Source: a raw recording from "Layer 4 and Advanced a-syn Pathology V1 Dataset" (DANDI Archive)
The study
Alpha-synuclein preformed fibrils, which seed Lewy-like aggregates, were injected into mouse primary visual cortex (V1), and neuronal calcium was imaged there in vivo months later. The collection follows layer 4 activity at 3-6 months and a later stage of pathology in a second mouse line.

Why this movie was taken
It is one of many runs, a spontaneous-activity run from live Scnn1a-Cre:GCaMP8s mouse 1087, 4 months after injection. The file does not say whether this mouse got fibrils or was a control. GCaMP8s, targeted mainly to layer 4 excitatory neurons, brightens when they fire; it does not label aggregates. Left: two-photon fluorescence at fixed contrast. Right: same field, dF/F above each pixel's 30th percentile in this clip, black 0% to white +75%; fine speckle is noise and embossed edges are tissue motion. The clip is an excerpt (raw frames 2071-2670 of 3000, acquired at 10 Hz), four averaged per frame, 0.4 s apart, 0-59.6 s from the clip start. Frames were rigidly aligned (largest shift 5 px) and smoothed; bleaching was not corrected. Averaging blurs fast events. No spatial scale is recorded; the picture may be rotated or mirrored.

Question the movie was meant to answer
Without a stated visual stimulus, which cells in this field change in brightness, when, and are the changes separate or shared?

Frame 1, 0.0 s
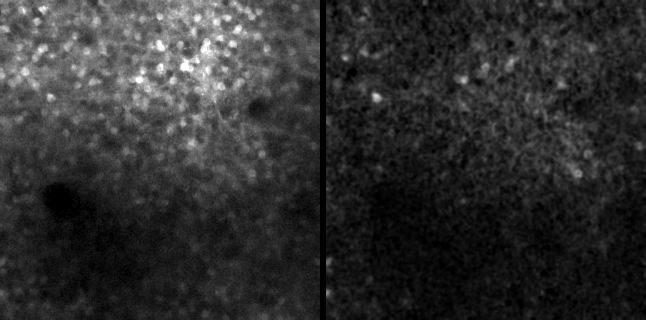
Layer 4 excitatory neurons of mouse visual cortex are the cells here: small, densely packed somata, embedded in a neuropil of their own dendrites and axons. In V1 generally, these cells receive thalamic input and excite one another and the upper layers, while inhibitory neurons, largely unlabelled here, restrain them. When a cell spikes, calcium enters through voltage-gated channels and binds GCaMP8s, so brightness follows recent firing, outlasting the spikes themselves. With no stated stimulus, the run probes activity driven by ongoing thalamic and recurrent input and by behavioural state. Fibril-seeded alpha-synuclein could alter that balance, but this mouse's treatment is unknown and aggregates are not visible.

At this moment the network is mostly quiet, with a few scattered neurons above their own baseline, the strongest standing apart from the others. Two neighbouring cells in the close-up light up as rings, as expected when the sensor fills cytoplasm but not nucleus. The surrounding neuropil is only weakly raised, so a strong population-wide event is not under way. Many resting-bright somata show little dF/F; their brightness probably reflects sensor level or steady calcium. Labelled cells thin out across the dim half, perhaps through uneven expression or depth, and the round dark gaps are probably blood vessels.

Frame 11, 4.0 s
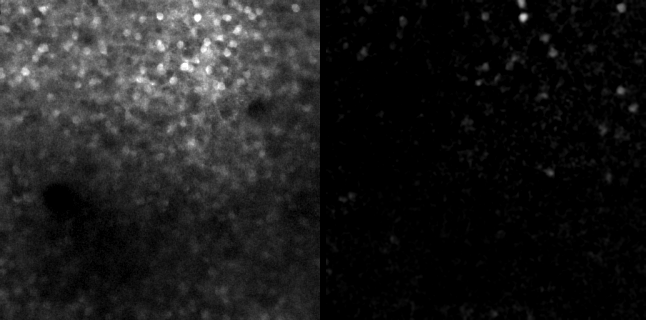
Layer 4 neurons take turns here, in overlapping bouts rather than one shared burst. By 0.8 s three separated somata have risen strongly, two of them from a weak signal at the start. A neighbouring cell joins most clearly at 2.0 s, and another beside it brightens by 3.2 s, as does a cell beyond the smaller vessel. Meanwhile the strongest starting cell fades, and two of the first three dim markedly by 2.8 s. The third is still bright at 4.0 s; GCaMP8s usually decays well within a second of single spikes, so this neuron probably kept firing. Overlapping onsets could reflect shared thalamic or recurrent drive, but most labelled neighbours do not join, and one such sequence does not show that these cells are connected.

The background drops, returns and drops again across active and sparse regions alike, so brightness or focal shifts may contribute; my earlier reading of weak neuropil elevation is therefore uncertain.

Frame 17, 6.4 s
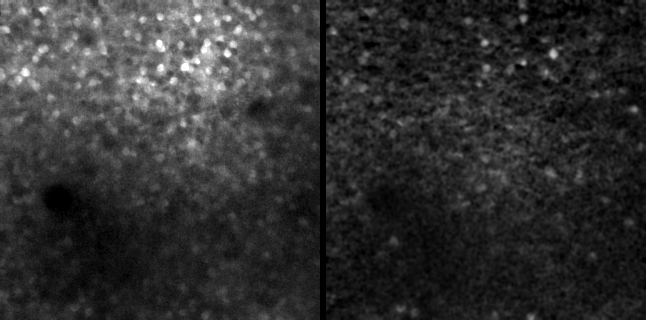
Individual layer 4 neurons keep handing activity on, now with different durations. The cell still bright at 4.0 s stays strong through 5.2 s, then fades to a weak signal by 6.4 s, consistent with firing that was sustained and then slowed or stopped. A neuron in the densely labelled zone climbs to a strong signal by 4.8 s and holds it, while two others nearby strengthen more gradually. One cell beyond the smaller vessel peaks around 5.2 s and declines, and another nearby is prominent only briefly at that time. Separate decays argue against one shared drive setting every cell's response, though common input could still bias their onsets.

Around these somata the neuropil signal nearly vanishes at 5.6 s and rises broadly by 6.0 s, less in the large vessel and sparse half. Synchronous weak input to dendrites and axons could contribute, but the streaked texture at 6.4 s indicates tissue motion, so a network event is not established.

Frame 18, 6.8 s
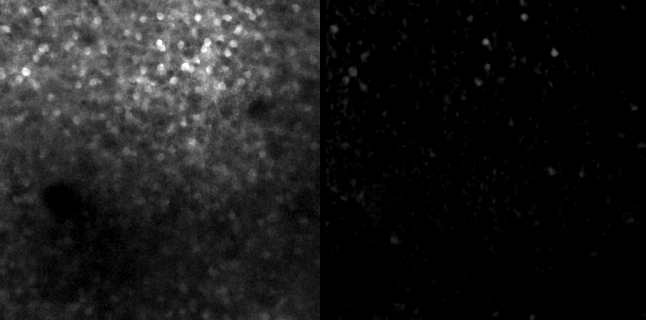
A small set of layer 4 neurons stays active while the signal around them collapses, so their firing is separate from whatever moved the background. The strong neuron in the densely labelled zone and several nearby somata remain above baseline, though dimmer. A cell between them that was prominent at 6.4 s falls almost to nothing, consistent with a bout ending. Near the field's edge, beyond the dense zone, one soma stands out more clearly among a few weakly raised neighbours and may be starting to fire, although the darker surround also makes it easier to see.

The neuropil drops within 0.4 s, by about 12% in dense tissue and 20% in sparse tissue. Neither the spread nor the speed settles the cause: neuropil in V1 layer 2/3 is coherent over at least 200 micrometres (PMC5519560), and GCaMP8s can decay this fast. The tissue does shift slightly, but sideways motion moves edges without darkening a whole field. The end of a shared input and a brightness or focal change therefore both remain possible, and modest dimming of individual cells need not mean less spiking.

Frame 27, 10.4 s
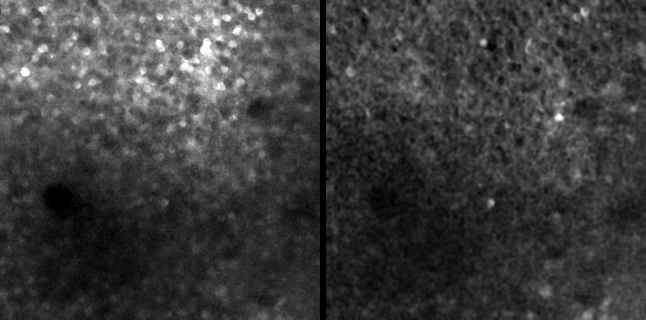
The layer 4 population falls almost silent, briefly co-activates, quietens and then brightens again. The neurons active at 6.8 s fade until almost none stands out at 8.0 s. At 8.4 s the tissue brightens together, by more than a sixth in dense tissue and more in sparse tissue, and one neuron in the sparse half jumps from baseline to near its maximum within 0.4 s while a few weaker cells rise around it. That common onset fits a brief shared drive. The field is dark again by 8.8 s, yet this neuron remains raised through 10.4 s at roughly half its peak, so it probably kept spiking on its own schedule while few others stood out.

At 10.4 s, after only patchy brightening at 9.6 s, the neuropil rises by about 30% in dense and sparse tissue alike; the sparse half looks weaker because dim areas are damped in the display. Many somata stay as dark gaps in this mesh, which would fit dendrites and axons receiving shared input that few cell bodies convert into strong firing. However, a high resting signal also shrinks a soma's dF/F, so shared input is only a possibility. A small spot beside the smaller vessel becomes the strongest signal; it could be an active soma or a process newly in focus.

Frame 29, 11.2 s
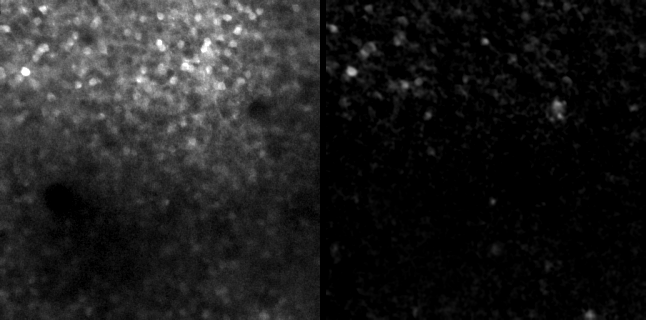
A few layer 4 neurons keep or gain activity while the tissue-wide rise disappears, so their signals are separate from it. In the densely labelled zone, one soma is weak at 10.4 s, clearer at 10.8 s and the strongest by 11.2 s. Because it climbs as its surroundings darken, it probably is firing more. Several cells near it also stay above baseline, perhaps through shared local drive. The neuron in the sparse half looks dimmer, but relative to its surroundings it has barely fallen, so its bout probably continues at a lower level.

Beside the smaller vessel, the compact spot is joined at 10.8 s by an adjoining patch, and both dim into a soma-sized, irregular signal. This could be a neuron with its process or two neighbouring structures; tissue motion may also reshape it.

The neuropil is still raised at 10.8 s and then falls by about 17% within 0.4 s, in dense and sparse tissue alike. A shared input that ends would also fade across the whole field, because V1 neuropil is widely coherent, so this uniformity does not separate it from a brightness or focal change.

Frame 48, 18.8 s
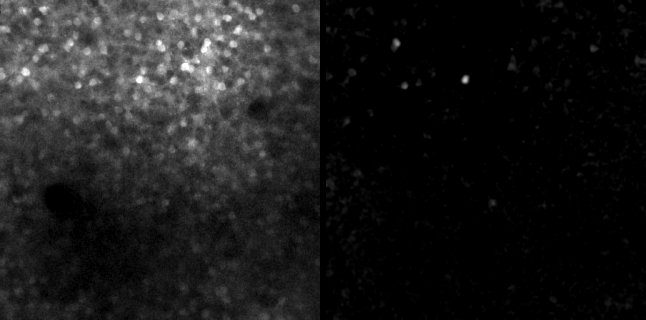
A new set of layer 4 neurons takes over, and one becomes the most persistent of them. In the densely labelled zone, this neuron is near baseline at 12.4 s and strong by 13.6 s. It looks weaker at 17.6 s and strong again at 18.8 s, but relative to its surroundings it stays raised throughout and is highest near 18.4 s, which suggests sustained, fluctuating firing. A second dense-zone neuron follows the same course from 13.2 s. One below the dense zone is brief instead: it peaks near 13.6 s, fires again around 16.0 s and is gone by 17.6 s, while another flares at 14.8 to 15.2 s. The strong neuron of 11.2 s and the patch beside the smaller vessel fade away.

Twice the activity gathers. About ten somata stand out at 16.0 s and again at 18.0 s, against two or three between, and at 18.0 s the persistent neuron, the second neuron and a third jump together within 0.4 s. Brief shared drive is plausible, although the tissue shifts slightly at 18.0 s. The neuropil swings across the whole field, rising by more than a fifth in dense and sparse tissue at 14.8 s and mostly subsiding by 15.2 s; whether this is shared input or an optical change is unresolved.

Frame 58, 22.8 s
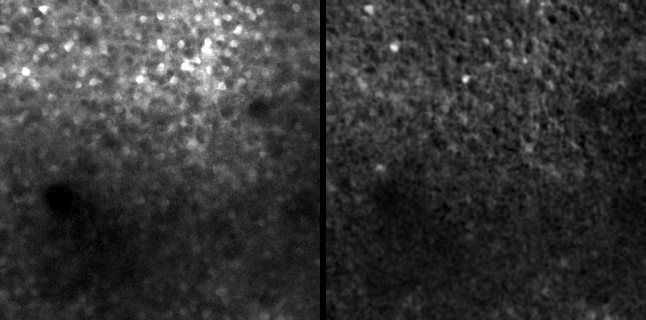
The most persistent layer 4 neuron keeps firing at a slowly declining level, while its neighbours follow their own timing. Relative to its surroundings it has been falling since about 18.4 s, is weaker at 21.6 s than at 18.8 s, and is still raised at 22.8 s; its apparent peak at 20.0 s comes partly from a brighter background. A second neuron in the dense zone keeps a comparable signal at 18.8 and 21.6 s, whereas a third strengthens at 20.0 s and fades by 20.8 s. Beyond the smaller vessel, one soma is raised at 19.6 s and a different one at 20.8 s, each only briefly, again favouring separate bouts.

The neuropil is nearly dark at 22.0 s, then rises by about 30% across dense and sparse tissue by 22.8 s. Shared input is possible. Somata look embossed, so the tissue has also moved sideways; that sharpens edges but would not by itself brighten the whole field. A new spot beside the large vessel, appearing in this frame, therefore cannot yet be taken as firing alone.

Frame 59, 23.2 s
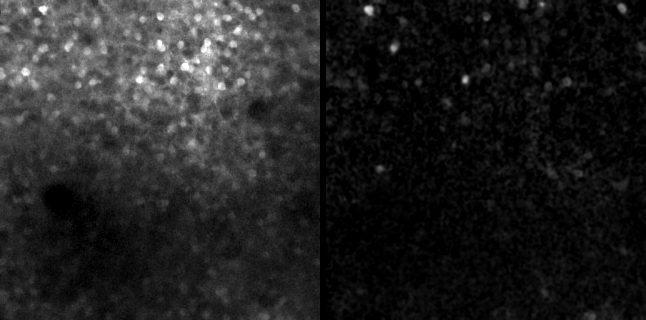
A sparse set of layer 4 neurons is still active as the tissue-wide signal disappears, so their calcium is not just part of that rise. Two well-separated somata that stood out at 22.8 s remain strong at 23.2 s; one is the persistent dense-zone neuron, now about ten seconds into its bout, and relative to its surroundings it has not dimmed. The spot near the large vessel also survives, weaker but rounder and soma-sized; this strengthens the case that it is an active neuron rather than only a motion artefact, as I cautioned at 22.8 s. Two other somata, far apart near the edge of the labelled zone, brighten while their surroundings darken, one of them from a faint signal, so both probably fire more. Their common timing could reflect shared input, but most labelled neurons between them stay quiet.

The neuropil falls by about 13% within 0.4 s in dense and sparse tissue alike, and the embossed texture goes with it, so the tissue has returned to its earlier position. Because coherent input would also rise and fade field-wide, this drop does not show whether the brightening was neuronal or optical.

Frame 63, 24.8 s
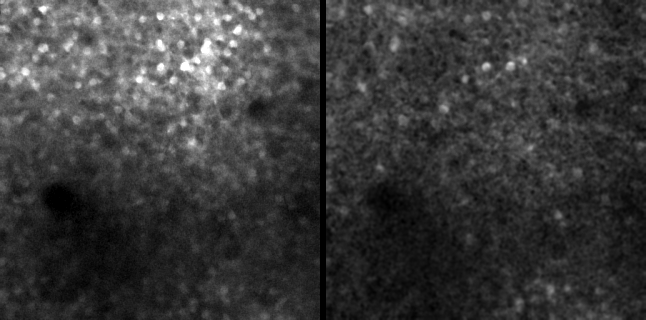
Layer 4 activity passes from one small set of neurons to another. The neurons that stood out at 23.2 s fade at different rates. One near the field's edge is almost gone by 23.6 s, so its rise was brief, while another stays raised until 24.4 s and is weak by 24.8 s even as its surroundings brighten. The persistent soma in the dense zone dims stepwise to near background by 24.4 s, so its bout, about eleven seconds long, probably ends here.

A new cluster then forms near it: one soma and a smaller neighbour brighten at 24.4 s, while their surroundings are still dim, and a third joins at 24.8 s. Shared local drive is plausible, but their connections are unknown.

The neuropil changes little between 24.0 and 24.4 s and then rises by some 13 to 18% in dense and sparse tissue at once by 24.8 s. Shared input is possible, and so is a common brightness change; the simultaneous rise does not tell them apart.

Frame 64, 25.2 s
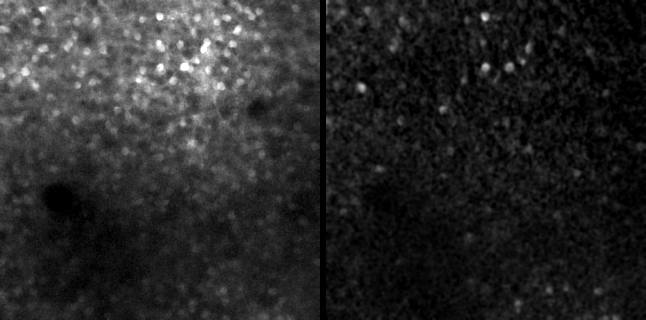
A local group of layer 4 neurons stays active as the field-wide signal subsides, so its calcium does not simply follow the background. The two strong somata in the dense zone and the smaller neighbour that formed the cluster by 24.8 s all persist with only modest dimming, which suggests firing that continued or only recently slowed. Two neurons well away from them, one near the field's edge and one across the labelled zone, go from faint to strong while their surroundings darken, so both probably fire more. Their similar timing could reflect shared drive, but most labelled cells between them stay quiet.

A narrow, elongated signal also appears beside the cluster, along a soma that is bright at rest. It could be a newly active cell, but a small tissue shift could produce the same sliver.

The neuropil falls by about a tenth in dense and sparse tissue alike. Such a fall fits a widely shared input fading as well as it fits a brightness or focal change, so the rise at 24.8 s remains unexplained.

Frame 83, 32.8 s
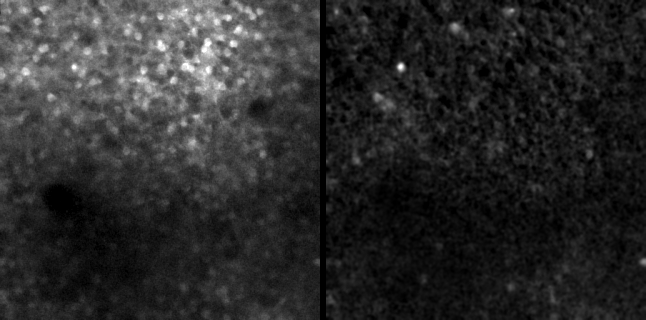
Layer 4 activity turns over again, through the deepest lull so far, to a different leading neuron. The local cluster of 25.2 s ends quickly: by 26.4 s only one of its somata is still weakly raised, probably as firing stops. The neuron near the field's edge fades then too, but is moderately raised again at 27.6 and 28.8 s, which fits a second bout. From 25.6 to 30.8 s no more than about three somata stand out at once, and around 28.4 to 29.2 s none does strongly, so this pause holds even after allowing for the background.

A neuron in the labelled zone then climbs from a faint signal at 30.4 s to strong at 31.6 s and stays near its strongest at 32.8 s, when its soma also stands out in the resting image. Such a build-up suggests sustained or repeated spiking. A neighbouring soma stays modestly raised and a diffuse patch appears beside it, possibly a process or second cell. Another soma flares at 31.6 s but is already weaker and broader at 32.8 s, so timing remains individual.

The neuropil brightens with streaked texture at 27.6 s, so the tissue moved then, and declines over the next 1.2 s to a nearly dark field at 28.8 s. That slower fall alongside the few active somata leaves waning input possible, as well as an optical change.

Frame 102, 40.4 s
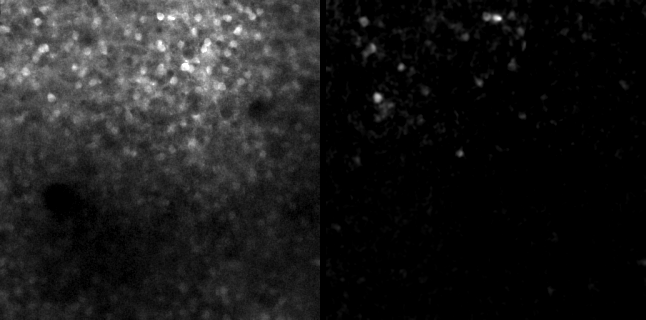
A dozen or so layer 4 neurons peak together at 36.0 s, against about three at most times before, then separate again. The leading neuron of 32.8 s weakens by 35.2 s and recovers, the neighbouring soma builds from faint at 34.0 s to its maximum, and a distant neuron flares from a weak signal, all reaching strong levels at 36.0 to 36.4 s. Their common peak coincides with a field-wide neuropil rise at 35.6 to 36.0 s, which fits shared thalamic or recurrent drive. However, the image blurs at 35.6 s and many resting-bright somata become dark gaps, so motion or focus contributes too. By 36.8 s the surroundings are dark while the same cells stay bright, so their calcium outlasts the rise.

They fade by about 38.8 s and a weaker joint rise follows at 39.6 s, again with the neuropil: the leading neuron, the neighbouring soma and a cell at the dense zone's lower margin all brighten. By 40.4 s the distant neuron is nearly gone, while the neighbouring soma is clearly raised. The patch beside it rose with it at 36.0 s but does not return at 39.6 s, which slightly favours a second cell over a process.

Two adjoining somata near the field's edge, rising from 39.6 s, are strongest at 40.4 s as the neuropil darkens, so activity has probably passed to a new local pair.

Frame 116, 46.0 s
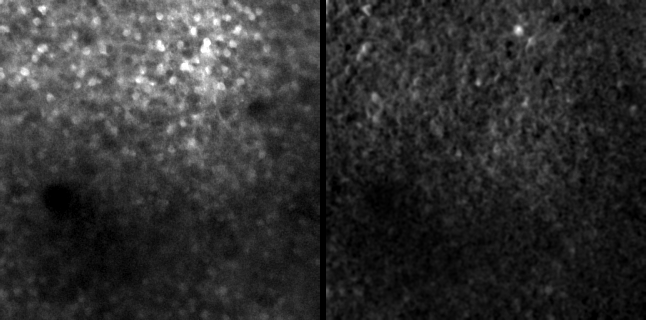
Several separated layer 4 neurons peak together, then decay apart. After a near-silent field at 41.2 to 41.6 s, the neighbouring soma of 40.4 s is very strong at 42.4 s, along with a cell at the lower margin of the dense zone and, toward the smaller vessel, the distant neuron that peaked with it at 36.0 s; weaker cells between them also rise. These cells had also faded relative to their own surroundings, so the lull was probably a real pause rather than only a background dip. The neuropil is close to its usual level at 42.4 s, without embossed texture, so the repeated pairing probably reflects drive that these cells share, thalamic or recurrent, rather than a field-wide artefact.

The strong trio dims by 43.2 s, while one weaker cell stays clear until 44.0 s before fading. The neighbouring soma alone recovers at 44.0 to 44.4 s, so timing within the group still differs. The edge pair of 40.4 s is weak by 42.4 s and then lost, consistent with a short bout.

At 46.0 s another soma near that edge, raised at 44.0 s but not at 45.2 s, becomes the strongest. It has probably fired again, but the streaked, field-wide rise and dark patches beside it indicate tissue motion.

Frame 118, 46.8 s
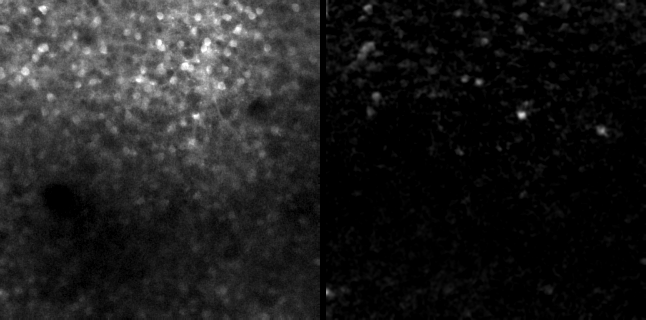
Layer 4 activity passes within 0.8 s from one neuron to several others, in staggered order. The soma that was strongest at 46.0 s has dimmed sharply by 46.4 s and is faint by 46.8 s. That fits a brief bout, although its fall alongside the background leaves room for motion to have exaggerated its earlier peak. A neuron in the dense zone stands out most at 46.4 s and then weakens, just as a small neighbour becomes clearer. At the zone's lower margin, the distant neuron that peaked at 36.0 and 42.4 s goes from little signal to the strongest by 46.8 s and also brightens in the fluorescence image, so it is starting another bout, while a cell beyond the smaller vessel rises with it. Both climb as their surroundings darken, so they are probably firing more; shared drive is possible, but most labelled neighbours stay quiet.

The neuropil falls in two steps, by a little over a tenth in all, across dense and sparse tissue. Slight displacement persists, but a fall this widespread could be fading shared input or a brightness or focal change.

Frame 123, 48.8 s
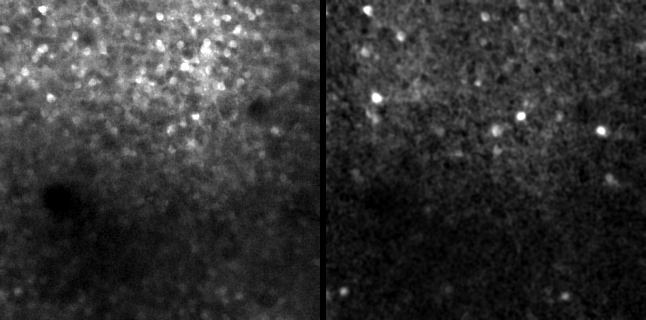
Several widely separated layer 4 neurons now stay active together for more than a second, and about ten somata stand out at once, against one to three in the seconds before. The lower-margin soma and the cell beyond the smaller vessel strengthen by 47.2 s and stay strong through 48.8 s, probably because they keep spiking; the display ceiling may hide changes in their rate. A third neuron across the labelled zone climbs from faint to strong by 47.6 s; it is the soma that peaked with the lower-margin cell at 36.0 and 42.4 s, so this pair has joined up again. A soma beside the lower-margin cell emerges only then and builds gradually. Two cells in the sparse half also persist from 47.2 s. Staggered recruitment with overlapping activity fits a shared rise in thalamic or recurrent drive that each cell answers differently, though most labelled neurons stay quiet.

The neuropil rises, collapses at 48.0 s and returns by 48.8 s, but the main somata outlast that collapse, so their activity is separate. The last rise is strongest in dense tissue, leaving shared input possible; slight tissue shifts may contribute, including to another soma's flare near the field's edge.

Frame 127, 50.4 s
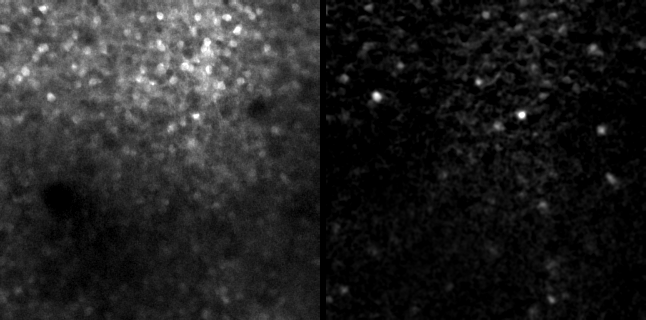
Layer 4 recruitment widens while the cells that were already active disengage at different rates. At 49.6 s nearly twenty somata stand out, against two or three at most moments before 47 s. The lower-margin soma stays near the display ceiling through 50.0 s and is still strong at 50.4 s, and the neuron across the labelled zone also persists, so both probably kept firing. The cell beyond the smaller vessel dims stepwise from 49.6 s, the soma near the field's edge is faint by 50.0 s, and the building neighbour of the lower-margin cell has weakened. Their overlap was therefore a set of individual bouts rather than one response ending together.

Other neurons take brief turns: one on the vessel's dense side and one in the sparse half peak near 49.6 s, then fade. Another beyond the vessel peaks at 50.0 s while its surroundings darken, so it probably fires more.

The neuropil fades over about a second, which leaves waning shared input possible. From 49.6 s the resting pattern matches earlier moments less well, many somata become dark gaps and the tissue starts to drift, so a change of focus probably inflates the recruitment. Movement of the animal could link the two, but behaviour was not recorded here.

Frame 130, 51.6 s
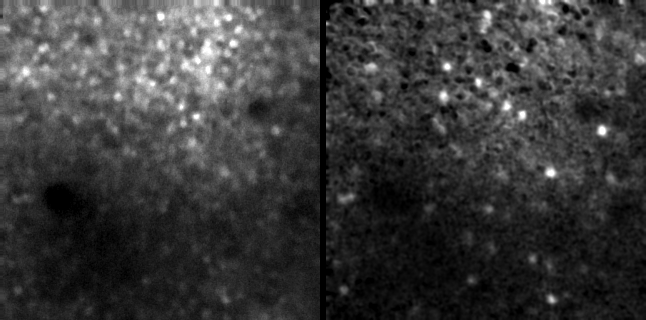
A shared upswing now gathers about twenty layer 4 neurons as the tissue itself moves. The cell beyond the smaller vessel, dimming at 50.4 s, climbs again to very strong by 51.6 s. A neuron below the dense zone builds alongside it, from no clear signal through faint at 50.8 s, so both probably spiked repeatedly. The lower-margin soma instead fades until 51.2 s and then rebounds within 0.4 s, just as a soma beside it and two others in the dense zone flare. That abrupt co-activation could be brief common thalamic or recurrent drive. The neuron across the labelled zone goes the other way, fading out by 51.6 s, so any such drive is selective.

The neuropil rises from 51.2 s, somewhat more in labelled than in sparse tissue, which fits shared input to dendrites and axons. However, 51.6 s is the most motion-blurred moment so far, the tissue is displaced further than at any earlier time, and many resting-bright somata become dark gaps, so the sudden flares are less secure than the gradual climbs. In awake mice, bouts of running shift the imaging plane in depth and can brighten or dim small structures (PMC7318612); running is only a guess here.

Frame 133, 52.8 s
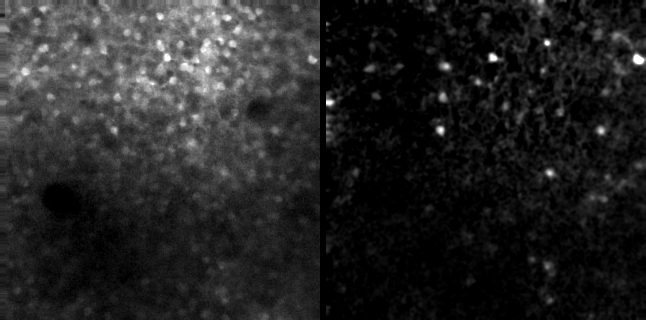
Layer 4 neurons keep being recruited as members of the upswing change places: more than twenty somata stand out from 52.4 s, so the wider activity has not ended. The lower-margin soma loses most of its signal by 52.0 s and its neighbour declines more gradually, so their abrupt co-activation was brief, or partly the motion at 51.6 s. Two dense-zone cells that flared then stay raised through 52.8 s. The cell beyond the smaller vessel and the neuron below the dense zone also remain raised, which supports repeated spiking behind their climbs.

At 52.4 s a soma at another part of the dense zone's margin goes from almost nothing to very strong, then loses about a third of that within 0.4 s. As it does, two neurons inside the zone and one near the field's edge become strong while their surroundings darken. Two of these three also brighten clearly in the fluorescence image, so they probably fire. Their common onset could reflect selective shared drive, since most neighbours stay quiet.

The neuropil falls back to its usual level in steps, unlike the count of active cells. The tissue stays displaced, with many dark gaps, so motion and focus probably add to the apparent recruitment without explaining each cell's separate timing.

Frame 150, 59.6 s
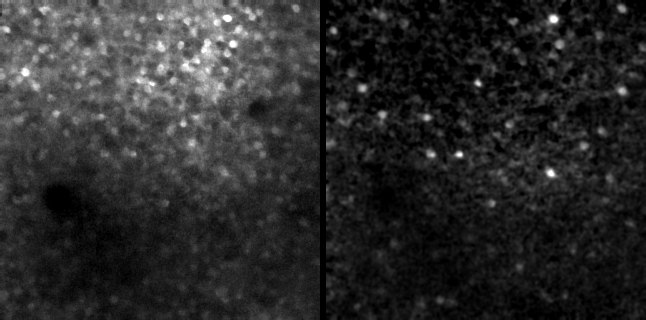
As the clip ends, layer 4 activity is broader than at any earlier time: typically about twenty somata stand out from 51.6 s onward, up to thirty at 53.6 s, against about three during the first 46 s. They still follow individual schedules. The two dense-zone neurons of 52.8 s are largely gone by 54.0 s, whereas the field-edge neuron stays strong and fades after that. One dense-zone soma climbs to its strongest near 55.2 s, then declines gradually. Another is very strong by 56.0 s, also brightens in the fluorescence image, and remains prominent at 59.6 s, so it probably keeps spiking. The neuron below the dense zone is raised throughout, even against the dark field at 54.0 s. Two neighbours along the zone's lower margin are clearer by 57.2 s and still raised at 59.6 s, which could reflect shared local drive. The cell beyond the smaller vessel halves by 58.4 s and stays low, so its bout probably ends.

The tissue's displacement is greatest around 51.6 to 53.6 s and then settles at a smaller, lasting offset, with many resting somata as dark gaps. A changed focal plane therefore probably adds cells, but it would shift them together, and most bouts here start and stop separately. A movement-linked change of state is a plausible cause; in one study, however, running in darkness left most layer 4 excitatory cells unresponsive (PMC5030095).

